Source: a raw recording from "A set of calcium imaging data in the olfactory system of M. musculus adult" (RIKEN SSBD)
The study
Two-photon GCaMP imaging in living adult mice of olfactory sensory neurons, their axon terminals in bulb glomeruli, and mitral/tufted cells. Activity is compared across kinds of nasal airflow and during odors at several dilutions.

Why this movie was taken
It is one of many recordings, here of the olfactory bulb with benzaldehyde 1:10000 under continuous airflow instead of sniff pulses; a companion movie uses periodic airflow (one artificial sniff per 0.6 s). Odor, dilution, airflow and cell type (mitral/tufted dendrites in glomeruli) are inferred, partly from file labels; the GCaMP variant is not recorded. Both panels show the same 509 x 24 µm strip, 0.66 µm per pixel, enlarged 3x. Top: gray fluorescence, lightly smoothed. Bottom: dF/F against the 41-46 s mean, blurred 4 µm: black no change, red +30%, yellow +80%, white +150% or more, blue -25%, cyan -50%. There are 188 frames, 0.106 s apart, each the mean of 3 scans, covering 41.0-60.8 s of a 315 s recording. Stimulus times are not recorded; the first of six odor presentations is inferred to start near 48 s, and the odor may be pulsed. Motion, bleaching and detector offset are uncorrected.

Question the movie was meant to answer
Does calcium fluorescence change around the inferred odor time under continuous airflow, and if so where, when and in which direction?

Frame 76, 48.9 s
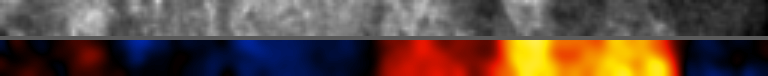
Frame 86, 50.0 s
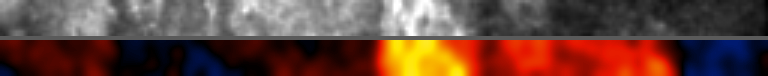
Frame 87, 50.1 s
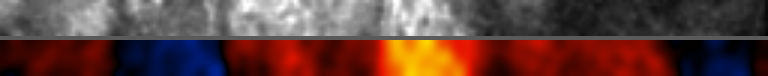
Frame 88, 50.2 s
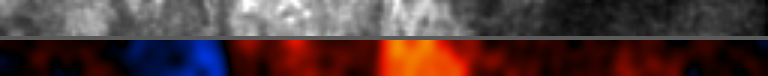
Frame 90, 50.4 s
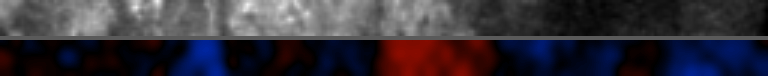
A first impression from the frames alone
Two-peaked joint activation under continuous airflow, ending after two cycles. Seen: about 0.9 s after the inferred odor onset, two neighboring stretches rise to roughly +80-115%, dip and rise again 0.5-0.6 s later with little loss of amplitude. Both then fall to baseline, and nothing similar follows before 60.8 s. The rest of the recording shows no strong 0.6 s rhythm. Inference: a second peak this strong suggests renewed drive, such as pulsed odor delivery, breathing-related input, or an intrinsic burst cycle triggered by odor. The companion movie peaks at nearly the same times, which favors delivery timing. Why it stops after exactly two cycles is unexplained.

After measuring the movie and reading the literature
Odor probably given in two puffs, answered twice
Two patches of the mouse's olfactory bulb brightened twice, about 0.6 seconds apart, during steady airflow, almost exactly as they did in the companion recording with artificial sniffs, most likely because the odor was delivered in two timed puffs.

Glomeruli in the mouse olfactory bulb gather input from receptor neurons and pass it to mitral and tufted cells, whose dendrites are probably what is imaged here. Usually each sniff carries odor in as a puff. In this recording airflow was constant, yet two stretches of the strip brightened twice.

What cannot be tested comes first. There is no valve, odor or breathing trace, and one of six presentations is in the clip. The cause is therefore inferred.

The observation holds. The dim tufts peak at about 49.15 and 49.73 s and the second glomerulus at 49.28 and 49.82 s. The double peak fills 15 of 38 column bins, one contiguous block, and the second peak keeps a median 89% of the first. Nothing else in the clip resembles it (score 2.5 elsewhere, 15.0 in the event). Motion and repeated frames do not explain it, and averaging over 0.106 s cannot create a 0.6 s interval. A third, weakly responding stretch roughly halves at its second peak.

The companion, with one artificial sniff per 0.6 s, points to the cause. The same 15 bins show two peaks at nearly the same times; the waveforms correlate at 0.96-0.99, against at most 0.53 at other times. The tuft intervals, 0.56-0.63 s, include its 0.600 s sniff clock, yet the constant-flow movie has no strong rhythm of its own in any of seven regions. A simple drive estimate falls to about zero or below between peaks and then returns.

The companion also hints at how long the odor acts. One sniff-following stretch loses its rhythm for two cycles and resumes at 50.45 s. This happens fully in only one of three such stretches; another is halved and one is unchanged. Under constant flow the same stretch shows no lower mean. So a two-cycle odor window is supported, not proved.

The best explanation, about 85% likely, is two odor puffs 0.6 s apart in a steady airstream, a way to separate odor timing from airflow timing. The response would then stop after two because the odor does. Breathing, an intrinsic burst cycle and an ON-OFF response are unlikely but not excluded.

The record says the odor may be pulsed. The probable source, Iwata et al. 2017, could not be read. The nearest paper opened shows mitral and tufted cells coupling to odor pulsed at 2 and 20 Hz (PMC9145232). What remains new is at most a calcium example under constant airflow, which the source may already contain.

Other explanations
1. Breathing, or incomplete continuous flow, chopping one odor step (about 6%). For: the interval is within a plausible breathing range, and no respiration trace exists. Against: no strong 0.6 s rhythm in 7 of 7 regions outside the event, including those strongly flow-modulated in the companion.
2. Intrinsic bulb burst cycle started by an odor step (about 5%). For: external tufted cells burst intrinsically (stated in PMC13116878). Against: interval equal to the sniff clock and no third cycle. Not excluded without an unpulsed step.
3. ON plus OFF response to one odor step about 0.5 s long (about 3%). Against: both peaks have the same sites and similar shape; the companion's suppression spans two cycles in one stretch. Not excluded without a valve trace.
4. Motion, focus, splice, averaging or display artefact (under 1%). Each frame is the mean of 3 scans (0.106 s), far shorter than the 0.6 s interval, so averaging can blunt but not create two peaks. The 4 µm blur and colour decoding act on space and amplitude, not on this timing. The peaks are also visible in the gray panel. The excerpt could hide differences in the other presentations.
5. Spontaneous event (under 1%). None comparable in either clip.

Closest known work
Nearest opened: PMC9145232 (Dasgupta et al.): mitral/tufted cells of naturally breathing mice couple to odor pulsed at 2 and 20 Hz (29 of 70 cell-odor pairs at 2 Hz), often more than to constant odor. Same: output neurons follow odor pulses. Differs: electrophysiology, breathing intact, no imposed constant nasal flow. Left as new: only the same kind of response in glomerular calcium under constant airflow, and that may already be in the unread source paper.
PMC8127944 (opened): mitral/tufted glomerular calcium follows odor fluctuations in plumes. Differs: awake, wide-field, natural plumes.
PMC3027679 (opened): rat; continuous clean nasal airflow gives no slow rhythm. Same: the missing rhythm outside the odor. Differs: LFP/units; no pulsed odor under constant flow in the passages read.
PMC6597857 (opened): artificial inhalation with two-photon imaging of mitral/tufted cells. Differs: flow and odor arrive together.
PMC13116878 (opened) and PMC12506969 (opened): cite Iwata 2017; the passages read do not describe its continuous-flow odor protocol.

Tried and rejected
- Strong residual 0.6 s rhythm in the main movie: absent in 7 of 7 regions; the same test finds it in 7 of 7 companion regions.
- Lower mean in the third stretch under continuous flow: not found (-0.6%, rank 0.68). A slightly raised 0.6 s amplitude there (rank 0.98) is noted, not claimed.
- Claim that all sniff-following stretches go silent in the companion: rejected; 1 of 3 does, 1 is halved, 1 is unchanged within its usual range.
- Two-peaked events elsewhere: none in either clip.
- A further movie: not in the list. Source paper: not found in the open collection.
- The drive estimate assumes one linear decay constant fitted to the same event, so it is indicative only. Companion second-glomerulus values reach the display ceiling, which leaves its interval poorly fixed (0.34-0.75 s).

